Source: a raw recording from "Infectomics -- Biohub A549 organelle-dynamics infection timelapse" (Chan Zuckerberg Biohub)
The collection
Live A549 human lung adenocarcinoma cells carrying fluorescent reporters are imaged over time by light-sheet and label-free microscopy, to follow organelles and markers with or without flavivirus infection. With this marker there are 30 Zika fields (five wells) and 6 uninfected control fields (one well). Fields of one well can overlap, so they are not independent replicates.

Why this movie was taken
It is one of the Zika virus fields (MOI 5), not chosen for what it shows, and may be uneventful. Left panel: fluorescence, green = G3BP1 (cytosolic; gathers in stress granules), magenta = pAL17 (viral infection reporter). From general knowledge, not the record, flavivirus sensors of this kind are anchored in the endoplasmic reticulum and move into the nucleus once cut by the viral protease. Right panel: label-free phase of the same field, one plane. 55 frames, 30 min apart, 3 to 30 h after infection (taking the archive's 'hours post perturbation' as the first frame); 0.227 µm per pixel. Fluorescence is a projection that may not span the cells' whole depth, shown at gamma 0.7 with fixed contrast; the brightest parts can saturate. Bleaching, drift and focus are uncorrected.

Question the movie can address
Do the distributions of G3BP1 and the reporter, and the cells' appearance, change over time, and if so when and in which cells?

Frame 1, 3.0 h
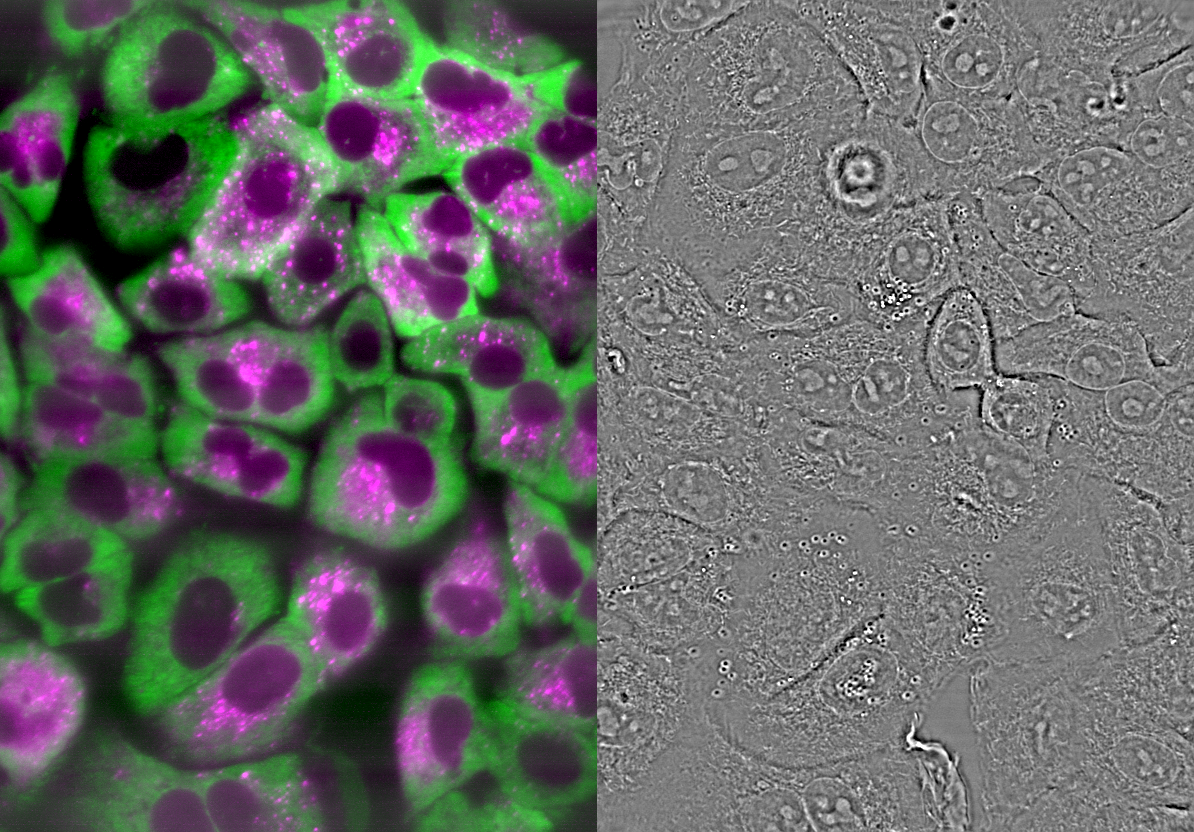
These A549 cells form a nearly confluent epithelial sheet, and each cell carries two readouts of its encounter with Zika virus. G3BP1 is an RNA-binding protein that normally stays dispersed in the cytosol. When stress stalls translation, it condenses with untranslated mRNA into stress granules, a response that flaviviruses are known to dampen in other work. pAL17 reports infection: if it works like similar sensors, viral protease must be made and must cut it before it moves into the nucleus.

At 3 h the cells look unstressed by this measure. G3BP1 fills the cytoplasm smoothly, is excluded from nuclei, and forms no clear granules. pAL17 sits mostly in puncta and clusters beside the nucleus, in one binucleate cell between its two nuclei. That is more punctate than a plain ER network, so some reporter has probably gathered in Golgi or lysosomal compartments. Nuclei hold only a faint signal, nearly absent in a low-expressing cell with an indented nucleus, so it probably reflects expression level or out-of-focus light rather than cleavage. Phase shows flat cells with intact nuclei and distinct nucleoli; some contain refractile droplets or vesicles, and one round body may be a detached or dividing cell. Incoming virus has probably had little time to make protease, so this serves as the baseline.

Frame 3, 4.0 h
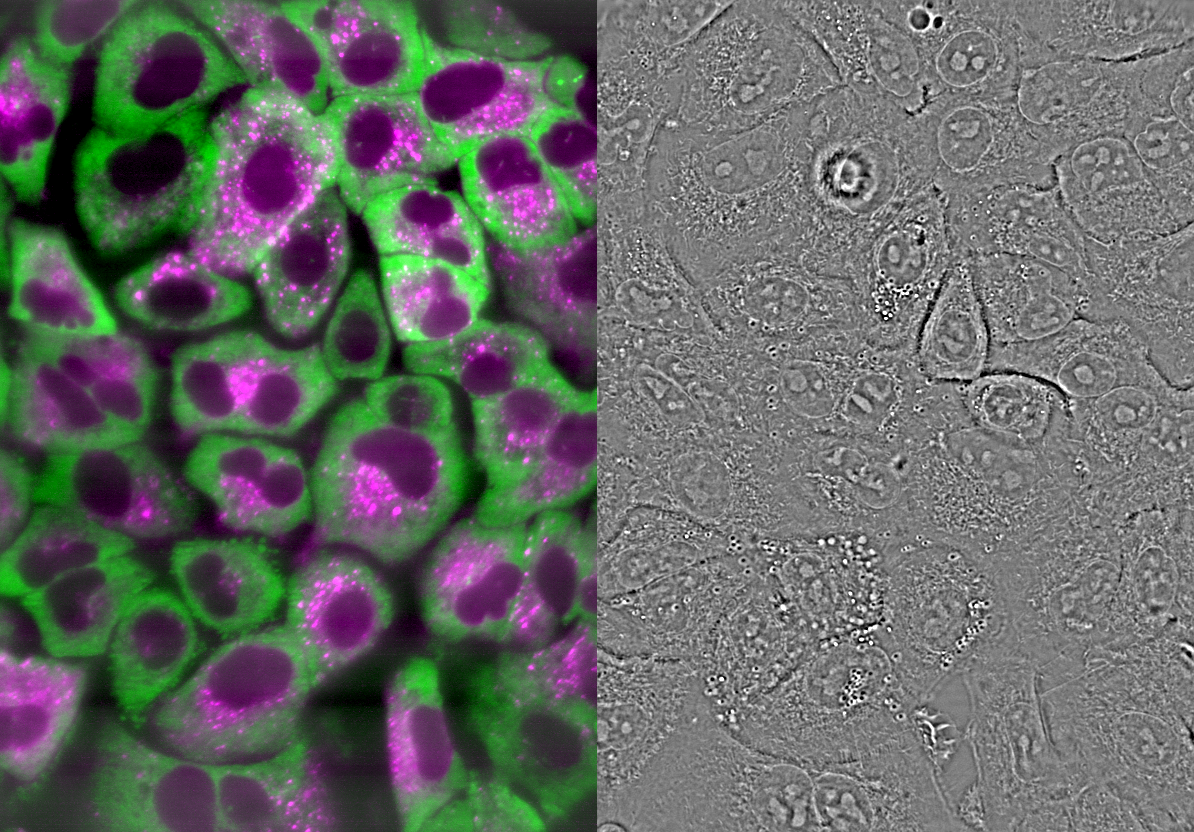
One cell in the sheet divided during this hour, so at least this cell could still progress through mitosis. At 3.0 h it was a large, flat, low-pAL17 cell that still excluded G3BP1 from a single nuclear area; it was probably about to enter mitosis. Half an hour later it was two rounded, blebbing daughters joined by a narrow waist, as expected of late cytokinesis, when the actomyosin cortex contracts. By 4.0 h both daughters have flattened back into the sheet, and G3BP1 again fills the cytoplasm around one re-formed nucleus each.

The infection readouts have not shifted. G3BP1 stays smooth, with no clear granules, and pAL17 does not build up in nuclei. Its puncta rearrange, spreading from a tight juxtanuclear cluster in one cell, which probably reflects ordinary vesicle traffic. The round body seen earlier is unlikely to be a dividing cell: it stays round above a flat cell with an intact nucleus.

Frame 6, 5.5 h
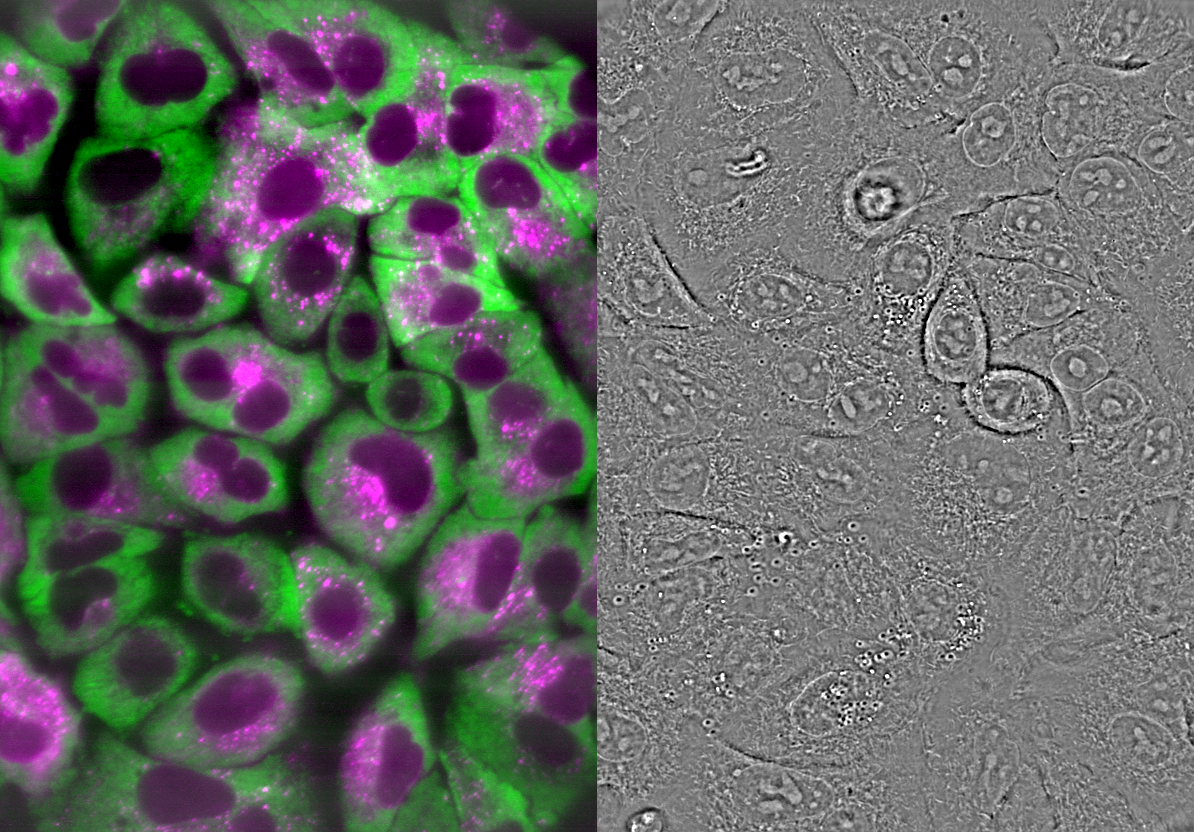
The sheet is still in the pre-response phase: cells shift against one another, but neither reporter shows a sustained change. G3BP1 stays diffuse, with no granules, so there is no sign of widespread translational arrest. Nuclear pAL17 stays low compared with its cytoplasmic puncta. That does not show the cells are uninfected, since viral protease may still be too scarce to move enough reporter.

In the binucleate cell, the pAL17 cluster between the nuclei loosens at 4.5 h and gathers into a tight ball by 5.5 h. Such back-and-forth fits microtubule-based transport of Golgi or lysosomal vesicles, probably unrelated to infection.

The two new daughters have flattened and now sit as ordinary low-pAL17 cells, so they have re-spread within about an hour and a half. A different pair stands out: two small, pAL17-poor cells that already touched at 3.0 h and keep strong phase edges, as expected of thick, poorly spread cells. They may be sisters born before imaging began. The rounder one now stands clear of the large neighbour it overlapped, with a sharper G3BP1-free nucleus.

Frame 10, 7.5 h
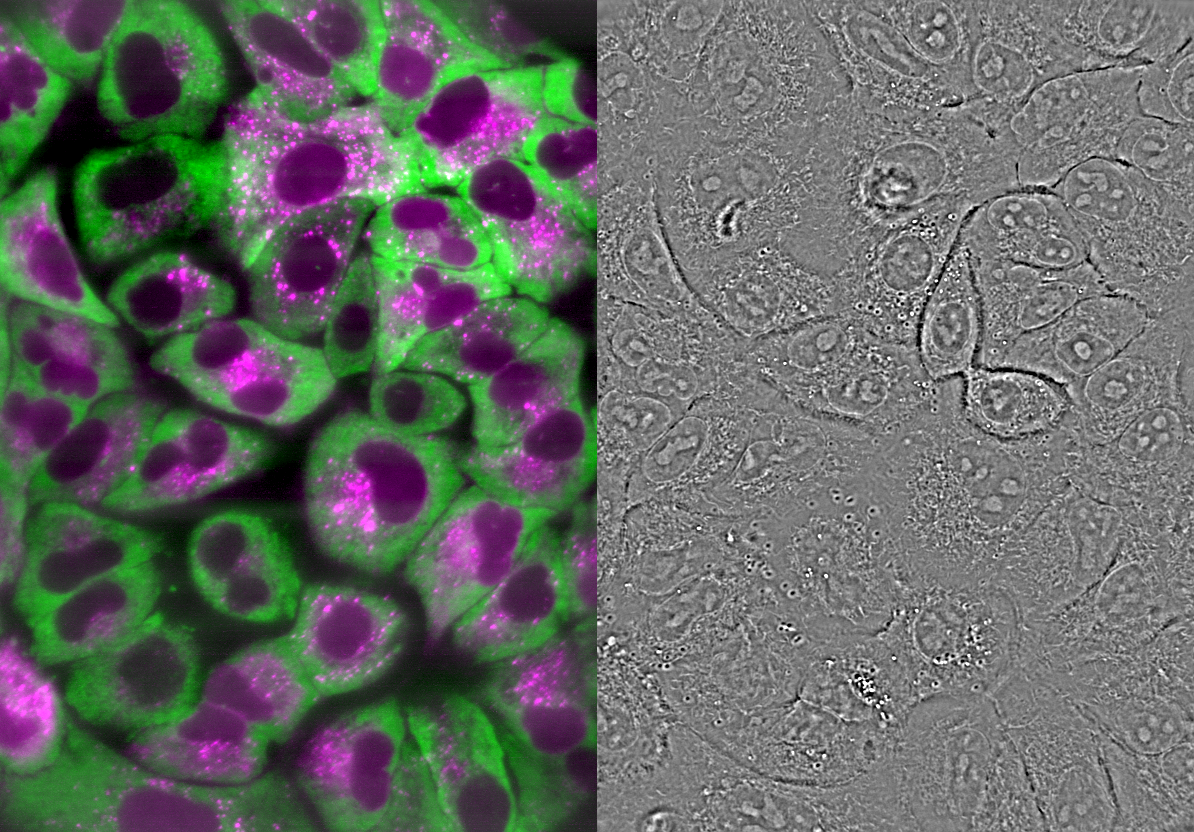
A second cell has divided, this one carrying many refractile droplets, so cell-cycle progression continues 6 h after exposure. It was flat around a single nucleus at 5.5 h. By 6.0 h it had rounded up, its nuclear area was no longer distinct, and pAL17 puncta were scattered through it, as expected once the nuclear envelope breaks down and Golgi and other endomembranes disperse. Two daughters with separate nuclei were present at 6.5 h, and by 7.5 h both had spread back into the sheet, with pAL17 puncta in their cytoplasm.

The daughters of the first division now differ. The lower one is flat around one smooth nucleus, while the upper one's nucleus pinches into two lobes by 7.0–7.5 h, so its chromosomes may have re-formed as two linked masses. The separate pair of small, thick cells keeps strong phase borders: one stretches into a spindle between neighbours and the other extends a pointed edge, so crowding or weak adhesion may be holding them back.

G3BP1 stays diffuse through all this. Nuclear pAL17 shows no clear rise, including in the new daughters, so neither a stress-granule response nor viral protease activity is yet detectable.

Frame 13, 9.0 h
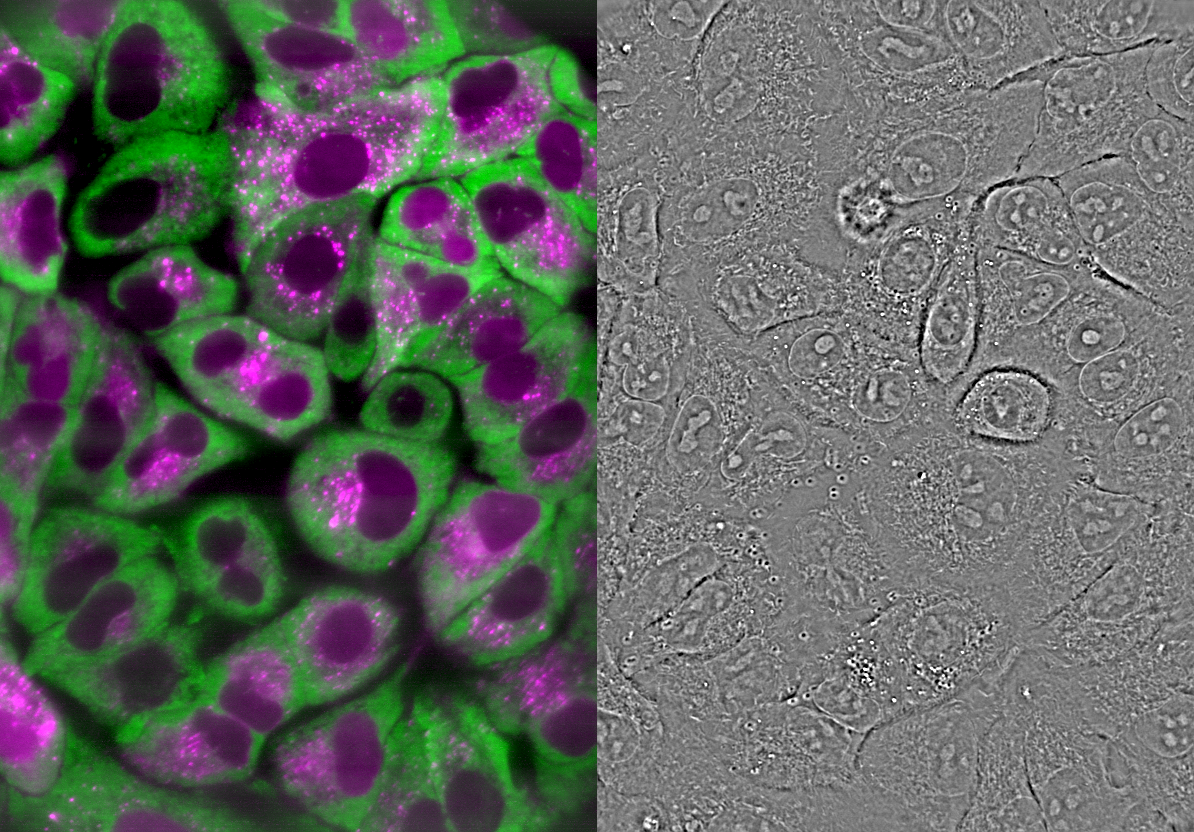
The sheet is still mostly quiet, but a few nuclei may be starting to gain pAL17. G3BP1 stays dispersed with no granules, so the cells show no sign of the translational arrest that would trigger stress-granule assembly. Both reporters dim together at 8.5 h, an imaging step rather than biology. Against that drop, the two nuclei of one small binucleate cell look brighter, and in a cell with a lobed nucleus at right the nucleus now slightly exceeds its cytoplasm, from about 0.7 times it at 6 h to 1.2 times. Thickness or focus could explain this, so it needs to persist before it counts as cleavage. In Zika-infected HeLa cells, viral RNA climbs steeply only from about 16 h [PMC10754076], so weak signals at 9 h do not mean these cells escaped infection.

The small, thick pair present since 3 h has lost its visible point of contact: one remains a narrow wedge between neighbours, while the other has become more compact, still with a strong phase edge.

The round body became ragged by 8.0 h, so it is probably a dead-cell remnant resting on the sheet.

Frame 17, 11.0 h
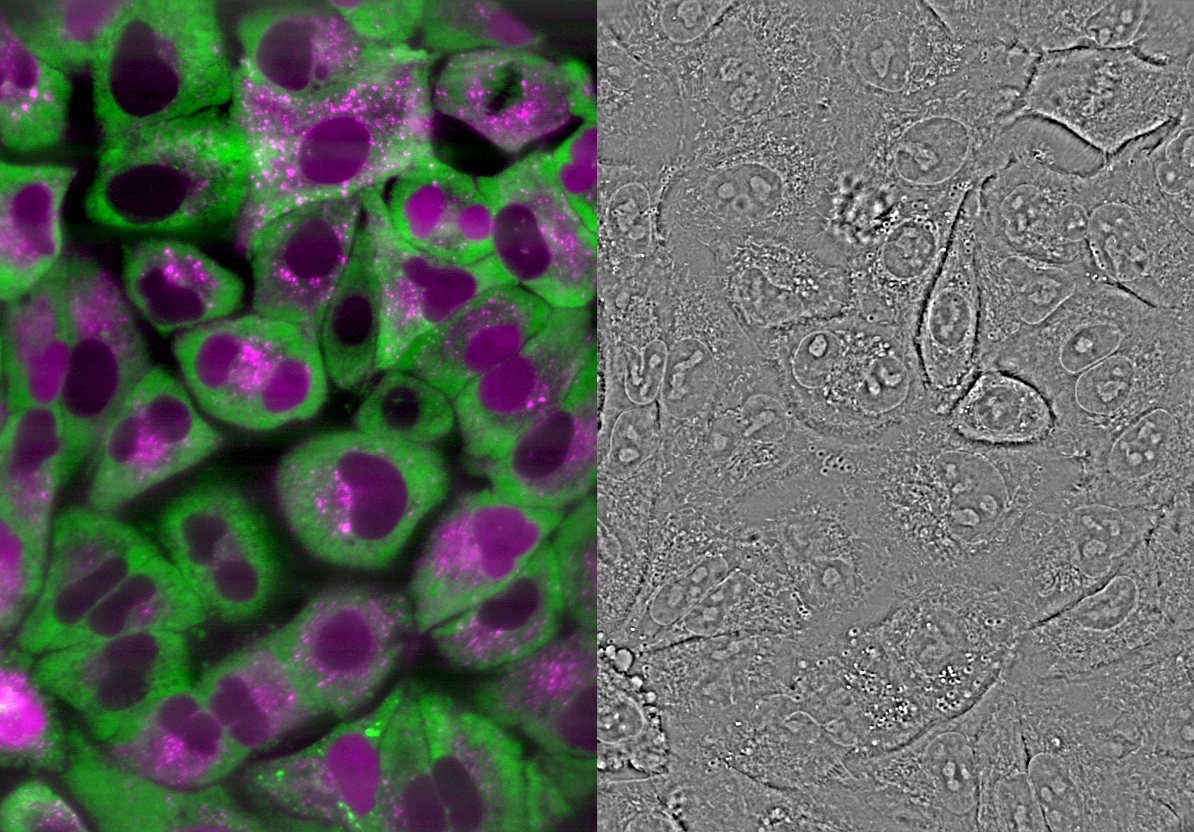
Nuclear pAL17 now gives the first plausible sign of viral protease activity, in a minority of cells. In the small binucleate cell flagged at 9 h, both nuclei have stayed brighter than most neighbours' through 11 h, while its cytoplasm holds few puncta. The lobed-nucleus cell's nucleus reaches about 1.6 times its cytoplasm. At the left edge, a very pAL17-bright cell reverses its pattern: its nucleus was darker than its puncta at 9.5 h and fills with reporter by 10.0–10.5 h. All fit cleaved reporter entering nuclei, though cell thickness could contribute. The left-edge cell then becomes compact and ringed by blebs or large vesicles, suggesting stress.

A cell near the lower edge has a bright nucleus too, with less punctate cytoplasmic pAL17. Bright G3BP1 spots appear around it at 11.0 h; they could be early stress granules or thick, folded edges, so they need to persist. Elsewhere G3BP1 remains diffuse.

Another cell, at the upper right, entered mitosis between 10.5 and 11 h. Its nuclear outline is gone, and a narrow central band excludes both reporters, probably the metaphase plate, with bar-like chromosomes in phase. As it contracted, a gap opened beside it.

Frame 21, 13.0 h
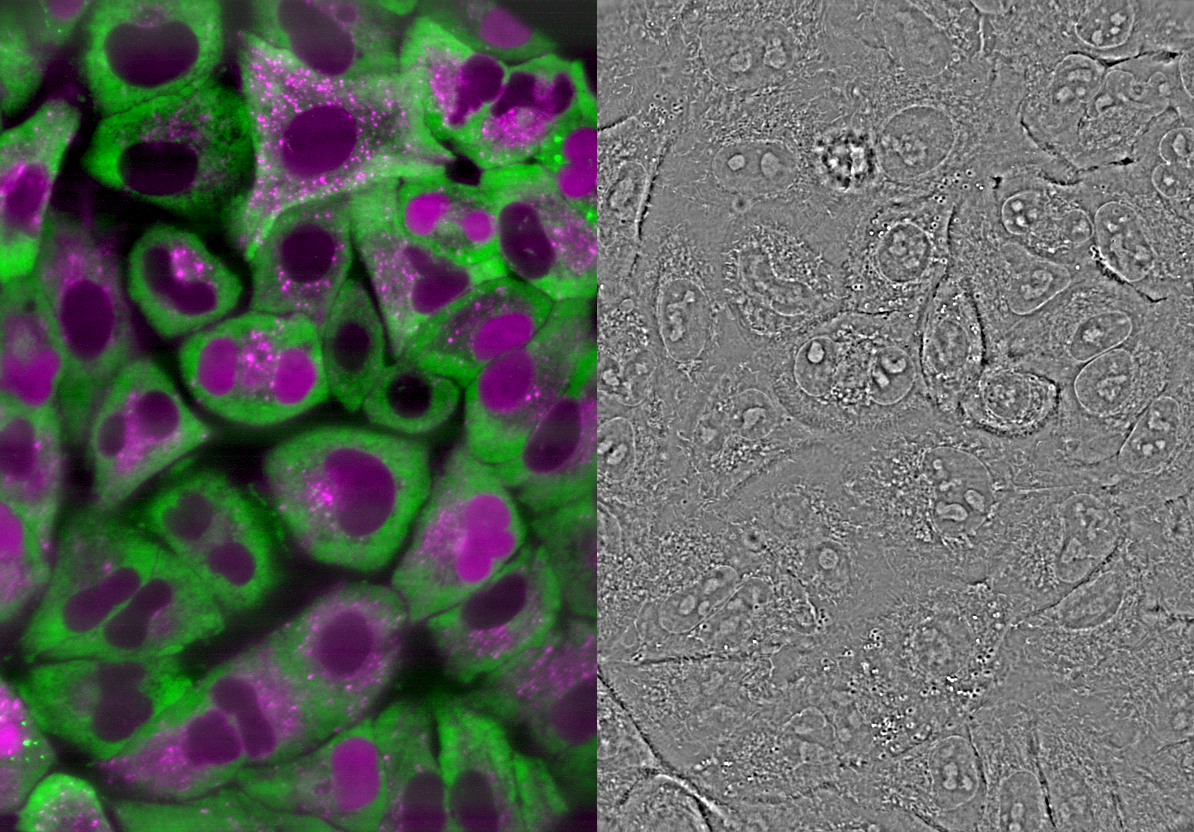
Stress granules now form in several cells, as a brief pulse in some and persistently in others. The compact, pAL17-poor cell of the small thick pair held smooth G3BP1 at 12.0 h, filled with discrete cytoplasmic granules by 12.5 h, and was diffuse again by 13.0 h. The lower-edge cell's spots lasted through 12.0 h and had dispersed by 12.5 h, which favours granules over folded edges; its nucleus stays pAL17-rich. The pAL17-bright left-edge cell gains granules at 11.5 h and still holds them at 13.0 h, and a right-edge cell with a pAL17-bright, two-lobed nucleus gains large ones by 13.0 h. In interferon-treated cells with hepatitis C virus, granules cycle as eIF2α is phosphorylated and GADD34 reverses it [PMC4996823]; that may apply to the pulses, but the compact cell shows no nuclear pAL17 to establish infection.

Nuclear pAL17 keeps rising in the small binucleate and lobed-nucleus cells, and both nuclei of the larger binucleate cell brighten, consistent with growing protease activity. The mitotic cell divided by 11.5 h, and by 13.0 h its daughters have multilobed nuclei. The left-edge cell's blebs cleared by 12.0 h, weakening my early-death reading.

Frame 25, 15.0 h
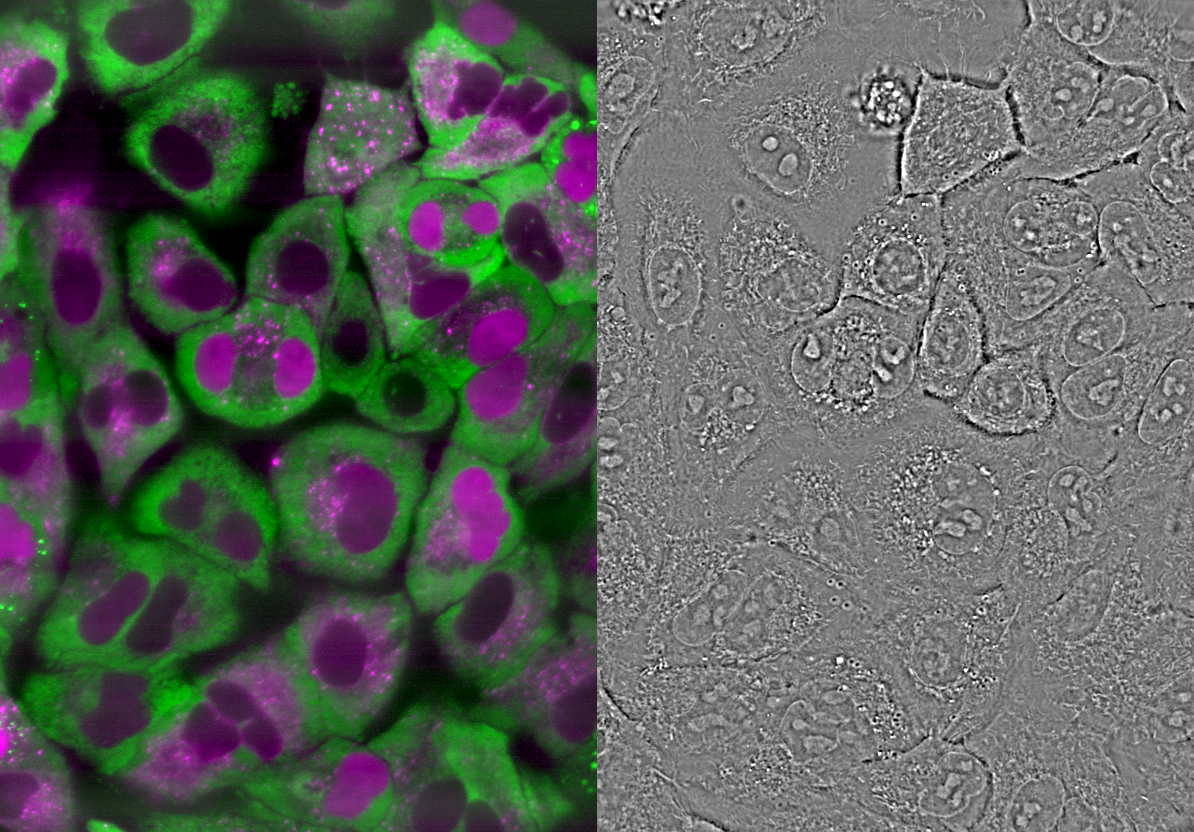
Viral protease is probably active in more of the sheet now: about four in ten measurable nuclei hold clearly more pAL17 than their surrounding cytoplasm, against none at 3 h. In the lobed-nucleus cell at right, the nuclear signal reaches about three times the cytoplasm, as expected if cleavage frees reporter to enter the nucleus; the large single-nucleus cell beside it rises to nearly twice. The larger binucleate cell's two nuclei continue to brighten as its pAL17 cluster loosens and a G3BP1-poor zone becomes clearer between them. A similar zone in the small binucleate cell could be remodelled, replication-associated ER, but crowded ordinary organelles could also exclude G3BP1.

The large cell with scattered pAL17 puncta has probably entered mitosis. It retracts its tail by 14.5 h, then contracts and loses its nuclear outline by 15.0 h, opening a gap. Its nucleus never brightened, so infection is not established there.

Stress granules persist in the pAL17-bright left-edge cell and in the right-edge cell, and a second left-edge cell with a bright nucleus gains them by 15.0 h; the compact cell has not re-formed its own. The dead-cell remnant carries faint G3BP1, now exposed over the gap.

